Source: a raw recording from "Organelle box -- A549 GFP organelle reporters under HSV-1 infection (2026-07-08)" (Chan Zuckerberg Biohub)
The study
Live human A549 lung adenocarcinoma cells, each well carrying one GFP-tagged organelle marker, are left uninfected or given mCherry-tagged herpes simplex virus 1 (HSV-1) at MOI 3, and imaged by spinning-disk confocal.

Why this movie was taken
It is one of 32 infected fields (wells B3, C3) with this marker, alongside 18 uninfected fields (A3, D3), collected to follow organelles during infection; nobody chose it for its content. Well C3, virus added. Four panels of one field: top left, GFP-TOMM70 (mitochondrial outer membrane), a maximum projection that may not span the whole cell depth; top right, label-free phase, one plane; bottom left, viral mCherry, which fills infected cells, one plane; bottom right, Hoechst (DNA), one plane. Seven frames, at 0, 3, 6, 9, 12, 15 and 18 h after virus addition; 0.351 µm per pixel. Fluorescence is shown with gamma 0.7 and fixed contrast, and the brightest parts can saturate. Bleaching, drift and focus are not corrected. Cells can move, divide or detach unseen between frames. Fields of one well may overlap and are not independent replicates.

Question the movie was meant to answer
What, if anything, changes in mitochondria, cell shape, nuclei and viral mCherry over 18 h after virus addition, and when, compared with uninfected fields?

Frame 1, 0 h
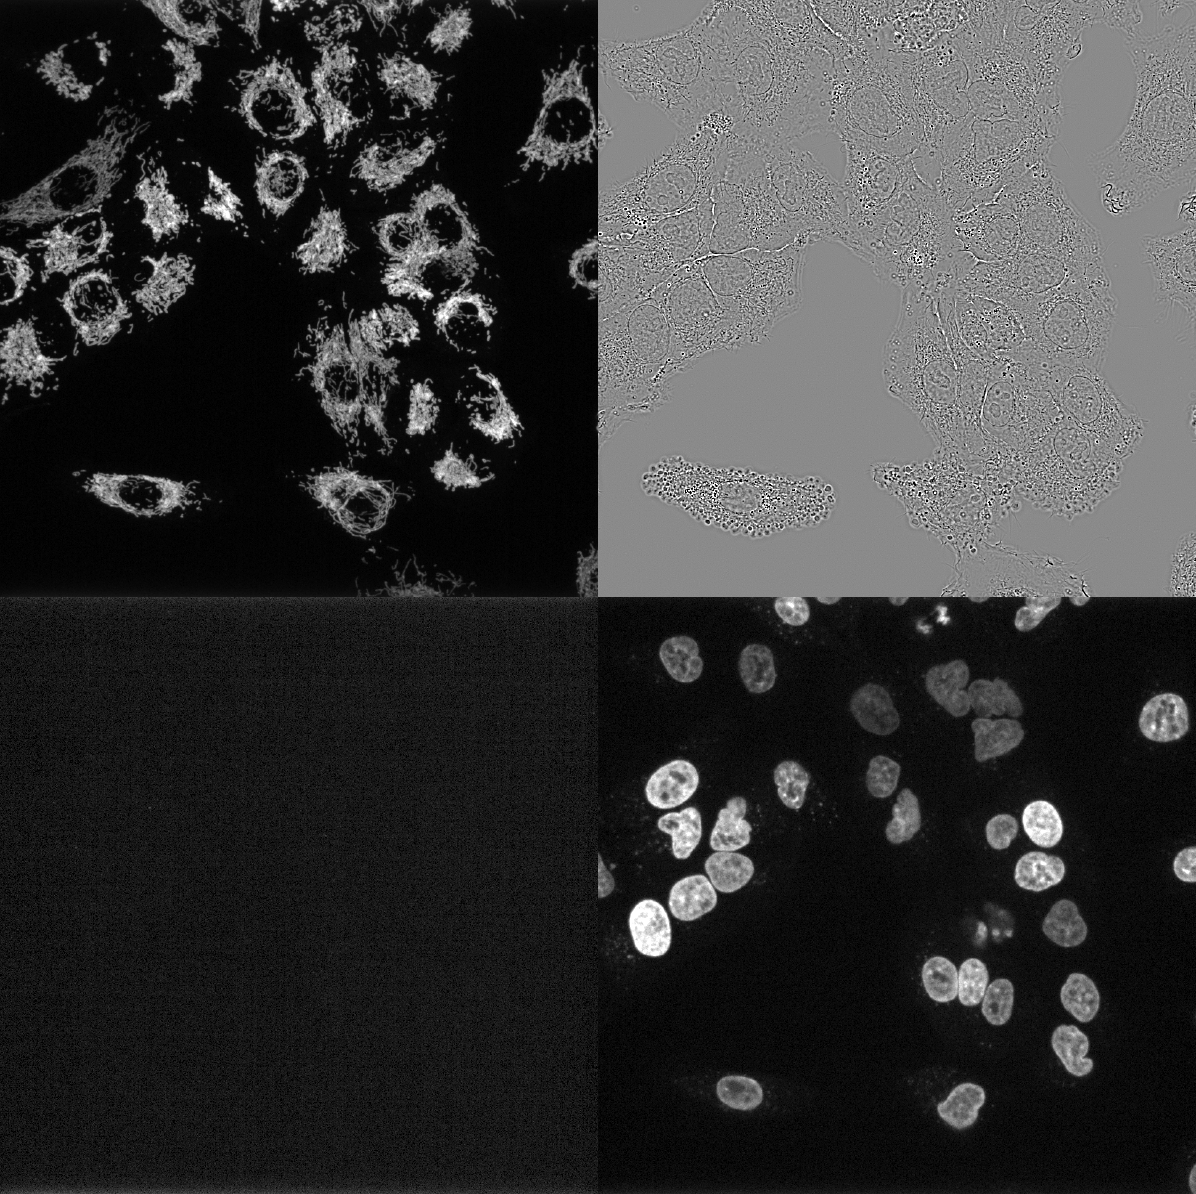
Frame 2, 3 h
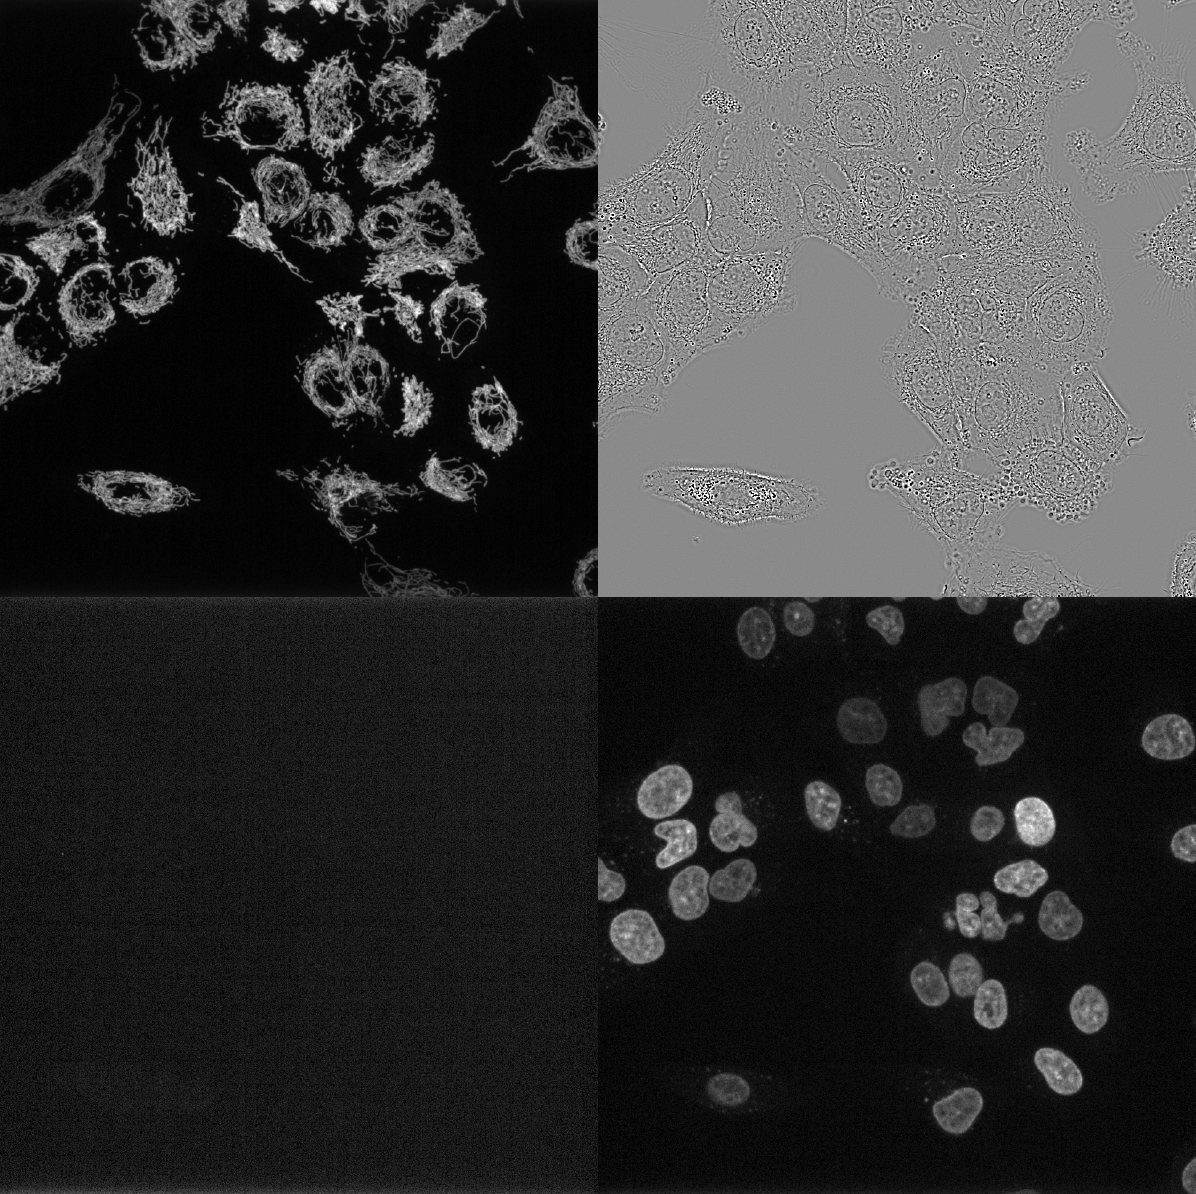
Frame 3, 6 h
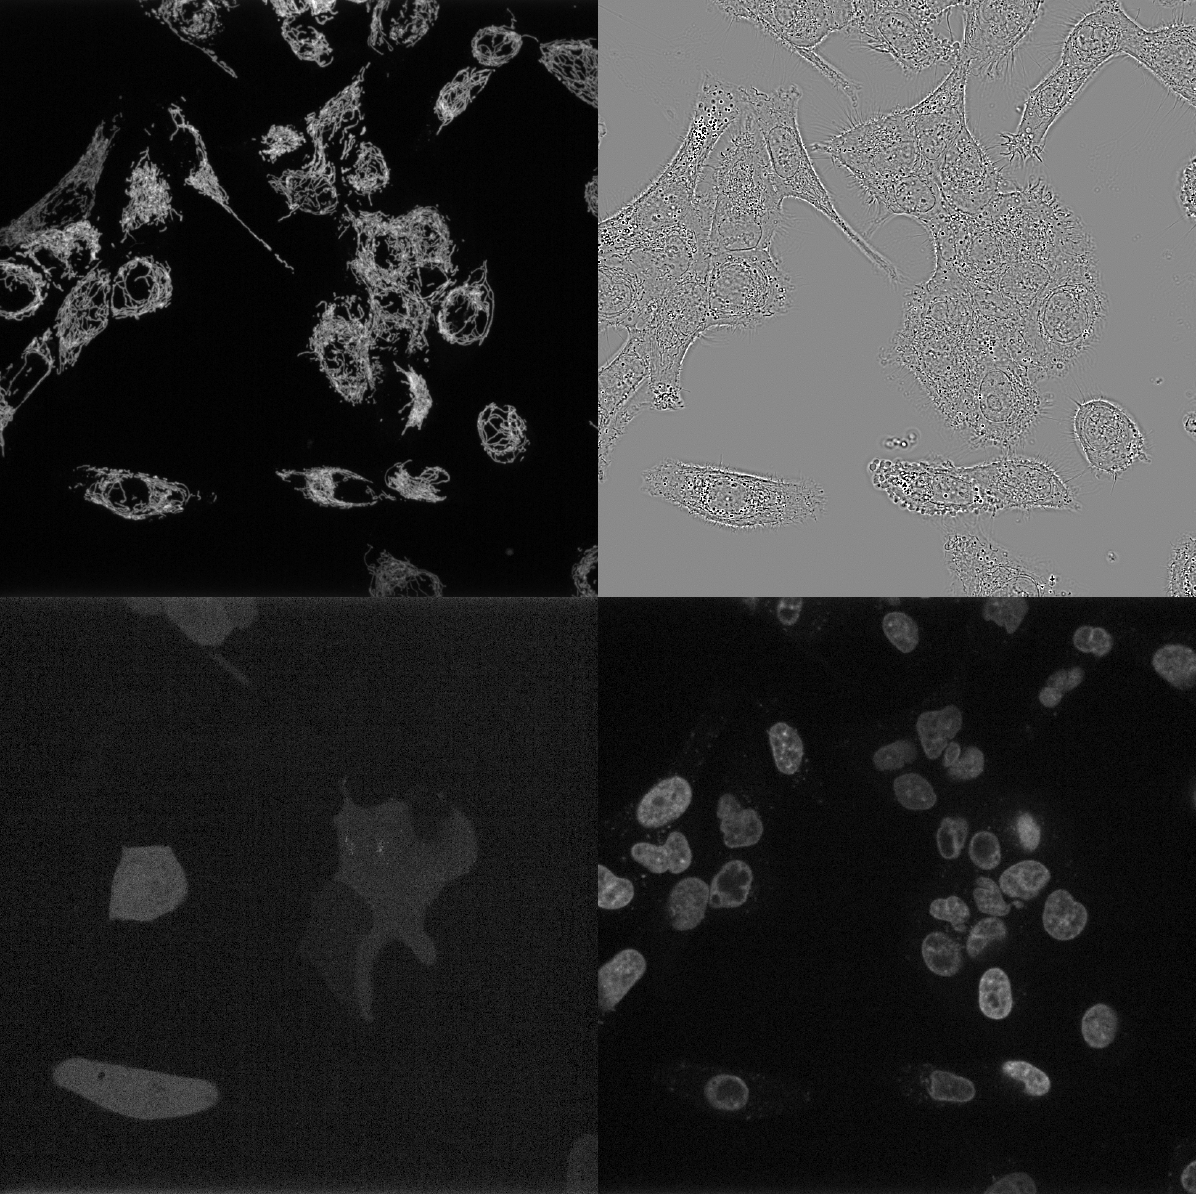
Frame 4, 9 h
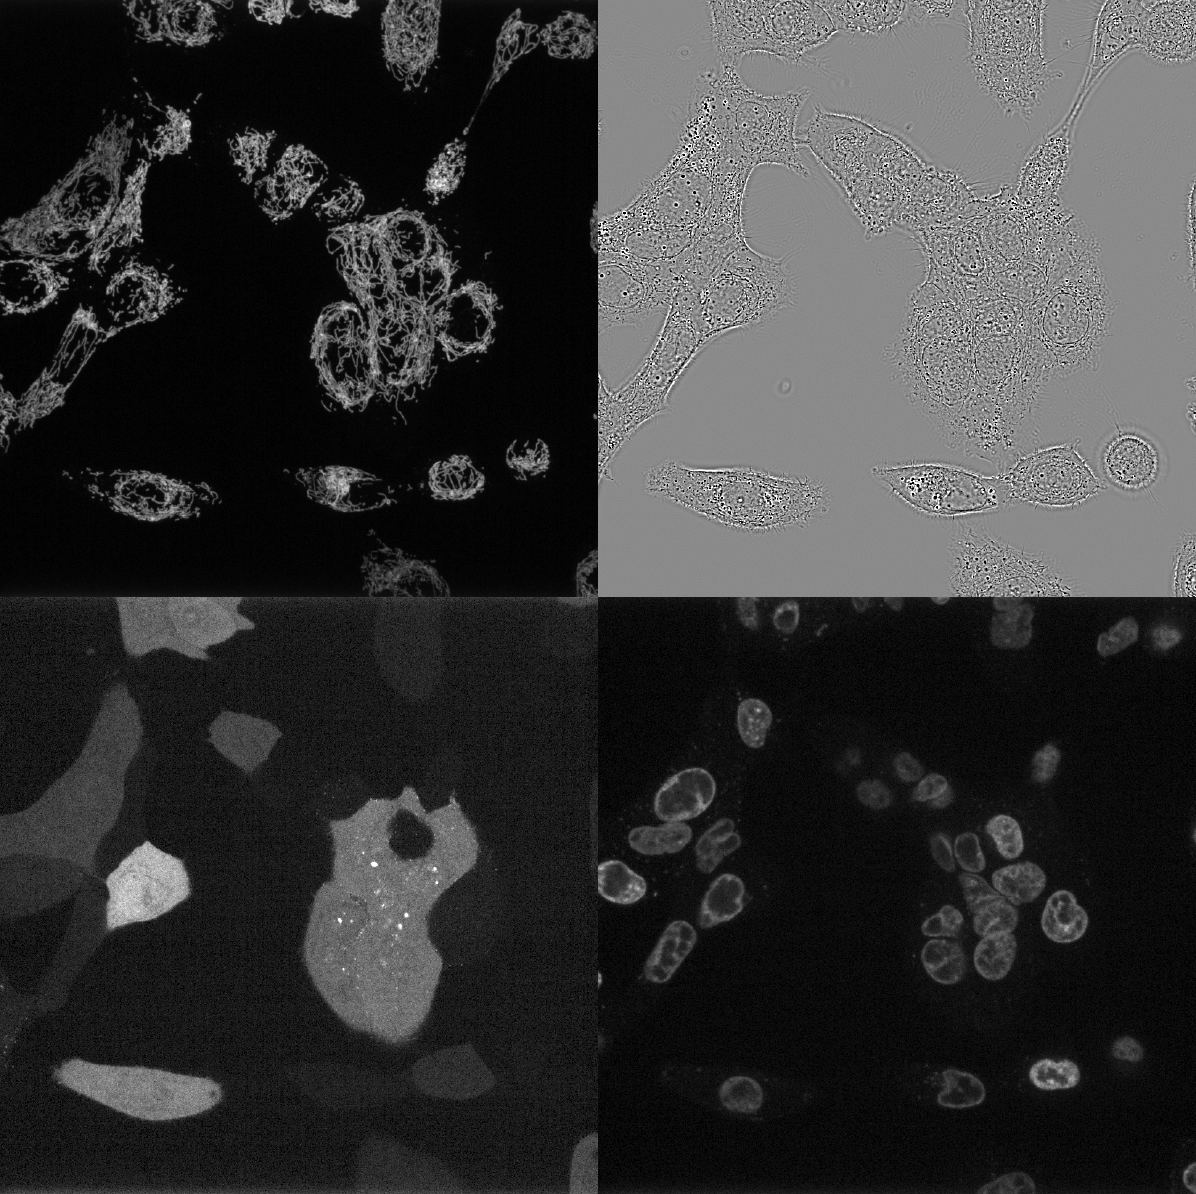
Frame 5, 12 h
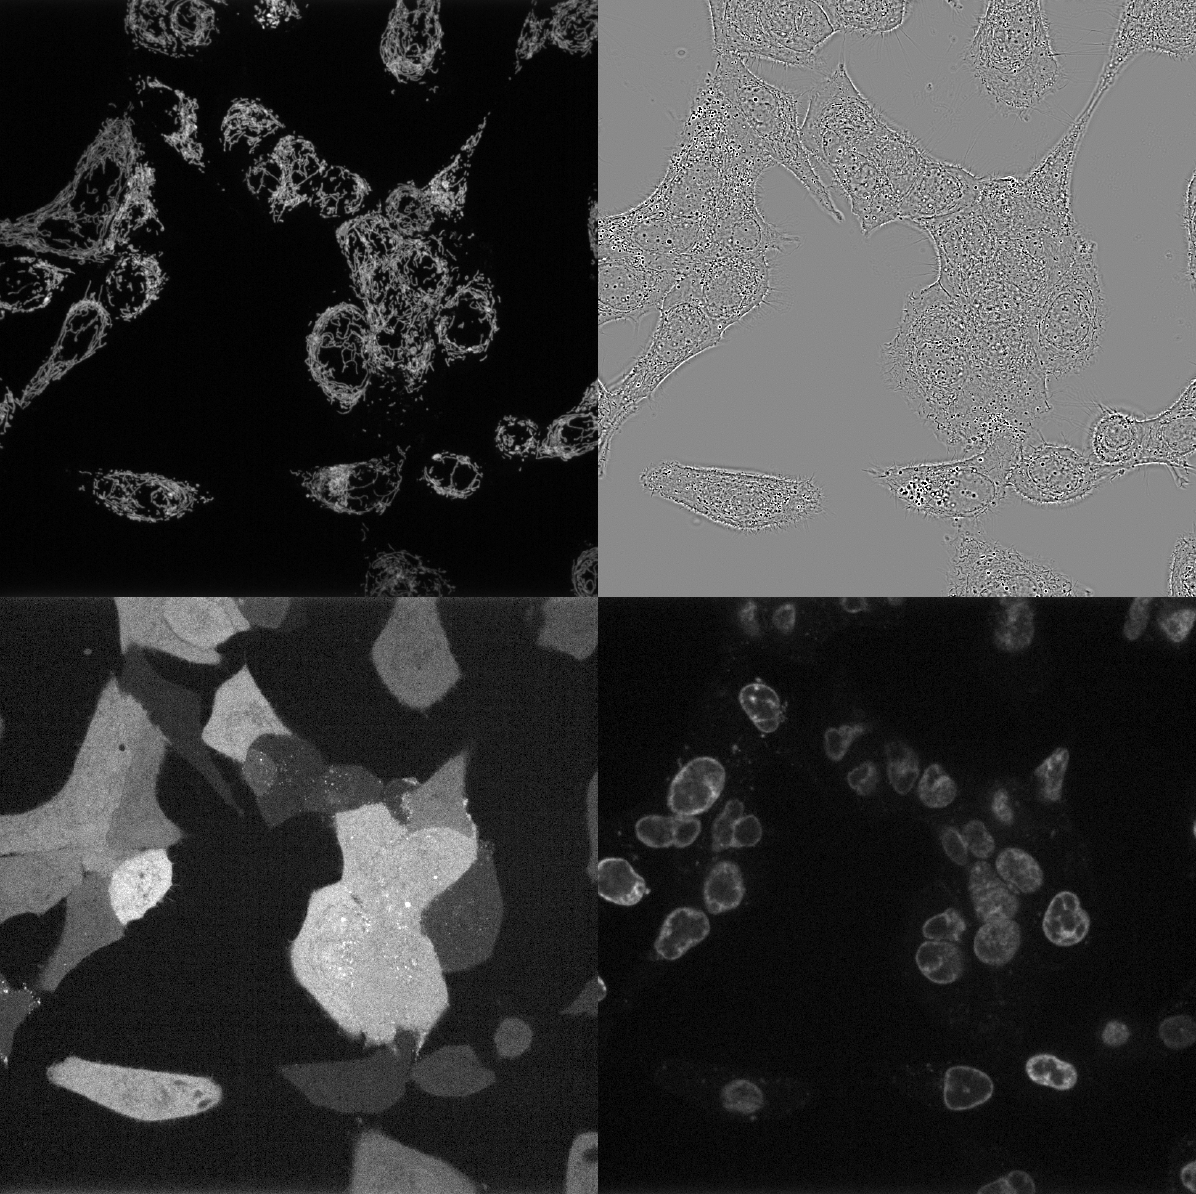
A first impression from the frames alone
Mitochondria lengthen before viral reporter is visible, then shorten as infection matures. Frames and notes: the average connected stretch rises from about 12 µm to 16 µm at 3 h, when every cell is mCherry-negative, reaches about 21 µm at 6 h, then falls to about 11 µm by 18 h. Uninfected fields stay near 10 to 13 µm, and two other infected fields repeat the pattern. Established: elongation and late fragmentation are both described for HSV-1, so the new part is the timing relative to the reporter. Inference: the first phase could come from entry, tegument or immediate-early proteins, or from a stress response to the inoculum (stress-induced hyperfusion), and the second from later viral activity or bioenergetic failure. Cell retraction stacks mitochondria in the projection, which could join separate pieces and inflate the 6 h value.

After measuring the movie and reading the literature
Mitochondria lengthen before virus glows, then shorten
In three filmed fields of lung cells given herpes simplex virus, thread-like mitochondria were already longer at 3 hours, before the virus's red marker could be detected, were longest at about 6–9 hours and were back to short pieces by 18 hours, while three untreated fields showed no such hump; whether the virus itself or the added fluid starts it was not tested.

What these movies cannot settle comes first: the record names no mock inoculum, and there is no inactivated virus or 3D stack here, so the cause is inferred.

What is seen is consistent. At 0 h all fields hold short, crowded tubules. By 3 h infected fields show longer threads, clearest at 6 h as wires wrapped around nuclei; by 18 h they hold rods and dots. Uninfected fields keep their texture while growing denser. Mean connected length in the main movie is 11.6, 18.1, 24.1, 22.0, 16.4, 12.4 and 10.8 µm. The hump appears in 3 of 3 infected fields and 0 of 3 uninfected ones, which stay at 9.2–12.5 µm. Following nuclei from 0 to 3 h, free ends fell in 62 of 72 infected zones against 37 of 76 uninfected. One uninfected field did fall in 12 of 14 linked zones, a small set.

Could maximum projection create this? Cells retract by 6 h, so pieces might merge. At 3 h the footprint is unchanged, and zones of matched mitochondrial length still change (25 of 29). Overlaying the 0 h image on itself, with stronger compression than observed, gives at most 13.8 µm against 19–24 observed. Dimming 6 h frames to 18 h brightness with noise leaves them long, so the later fall is not signal loss. Weak points remain: blur can mimic the rise in the top-hat measure, though frames sharpened; a ridge filter misses the fall; dense windows show no 6 h effect; late steps in matched zones are individually marginal. True 3D connectivity is untested.

'Before the reporter' holds: at 3 h mCherry is no higher than in uninfected wells, and 84 of 90 zones at 6 h are still dark but elongated. mCherry is a late-reading marker, so this does not place elongation before viral gene expression. Reporter brightness predicts little, except a weak link with fragmentation at 9 h (r=0.25, p=0.017). 'As infection matures' is supported by clock time, not by cell-by-cell viral load.

The likeliest cause is the virus, through host stress or early viral proteins; vhs shutoff precedes visible ICP4, but the step to hyperfusion is speculation here. Fluid exchange or starvation stays open for the 3 h step at 20–25%. Every scored zone is red at 18 h, so no spared neighbour helps.

The nearest paper, PMC11045090, reports elongation at 4 and 8 h and cites fragmentation after 18 h; PMC9262197 and PMC7948757 also report elongation, PMC8609356 fragmentation at 18 h. What remains new is the live reversal in the same fields and onset below reporter detection: a modest extension.

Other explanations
1. Inoculum fluid, medium or temperature change rather than virus. For: onset precedes mCherry and is field-wide; mock treatment of controls unrecorded; starvation can elongate mitochondria (established). Against: elongation continues to 6 h, and fixed-cell HSV-1 work finds it at 4–8 h. Not excluded; about 20–25% for the 3 h step.
2. Retraction and projection stacking. For: footprint falls 13–22% by 6 h. Against: unchanged at 3 h; length-matched zones still fall (25 of 29); simulated overlap reaches at most 13.8 µm; branch length between crossings, which overlap should shorten, rises in all three infected fields by top-hat (3.54->4.24, 3.45->3.87, 3.62->4.62 at 3 h), although D3_8 also drifts 3.35->3.65. About 3% as main cause; true 3D connectivity untested.
3. Focus, bleaching, segmentation. For: blur mimics the rise in the top-hat measure. Against: sharpness rises, controls dim alike, local measure unaffected, dimmed-noisy 6 h frames stay long. About 2%.
4. Reporter lag: mCherry is simply late, so 'before reporter' is not 'before viral gene expression'. Probably true, about 70% (established biology plus inference).
5. Loss of short-mitochondria cells. Against: zones 29->28, 36->35, 29->29 over 0–3 h and linked zones change. Below 5% early; late detachment possible.

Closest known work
Nearest: PMC11045090 (opened, passages). HSV-1 MOI 5: elongated mitochondria at 4 h and more at 8 h by cryo soft X-ray tomography; 2.0 -> 2.8–2.9 µm at 8–12 h by SBF-SEM; discussion cites fragmentation after 18 h. Same: early elongation, late fragmentation known. Differs: separate fixed/frozen samples of MEF or Vero; still long at 12 h, whereas here already shortening; no onset relative to a reporter.
PMC9262197 (opened, passages): U2OS, more long mitochondria at early and late stages. Differs: infected cells staged by reporter; no reversal.
PMC7948757 (opened, passages): HFF, TOM20, heterogeneous at stage 1 and elongated networks at stage 4; order differs from here.
PMC8609356 (opened, passages): THP-1 fragmentation at 18 h versus heat-inactivated virus; mentions UL12.5-linked hyperfusion in mouse cells.
PMC6070287 (opened, passages): early vhs shutoff, no mitochondria.
PMC9366835 (opened, passages): organelle contacts, mainly HCMV; no matching time course in passages read.
Left as new: the rise and reversal followed live in the same fields, with onset below mCherry detection.

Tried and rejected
Ridge-filter skeletons percolate and miss the late fall. Length-weighted mean is dominated by a few giant pieces. Predicting later mCherry from 3 h end density in linked nuclei: mixed signs, 3–21 links per field, no conclusion. Alignment to single-cell mCherry onset: not feasible at 3 h spacing with syncytia and few multi-frame links. Spared bystanders at 18 h: none among 81 scored zones. Overlap, retraction, dimming and noise as causes: rejected. Could not be run: 3D connectivity, mock inoculum, inactivated virus, polymerase inhibitor.

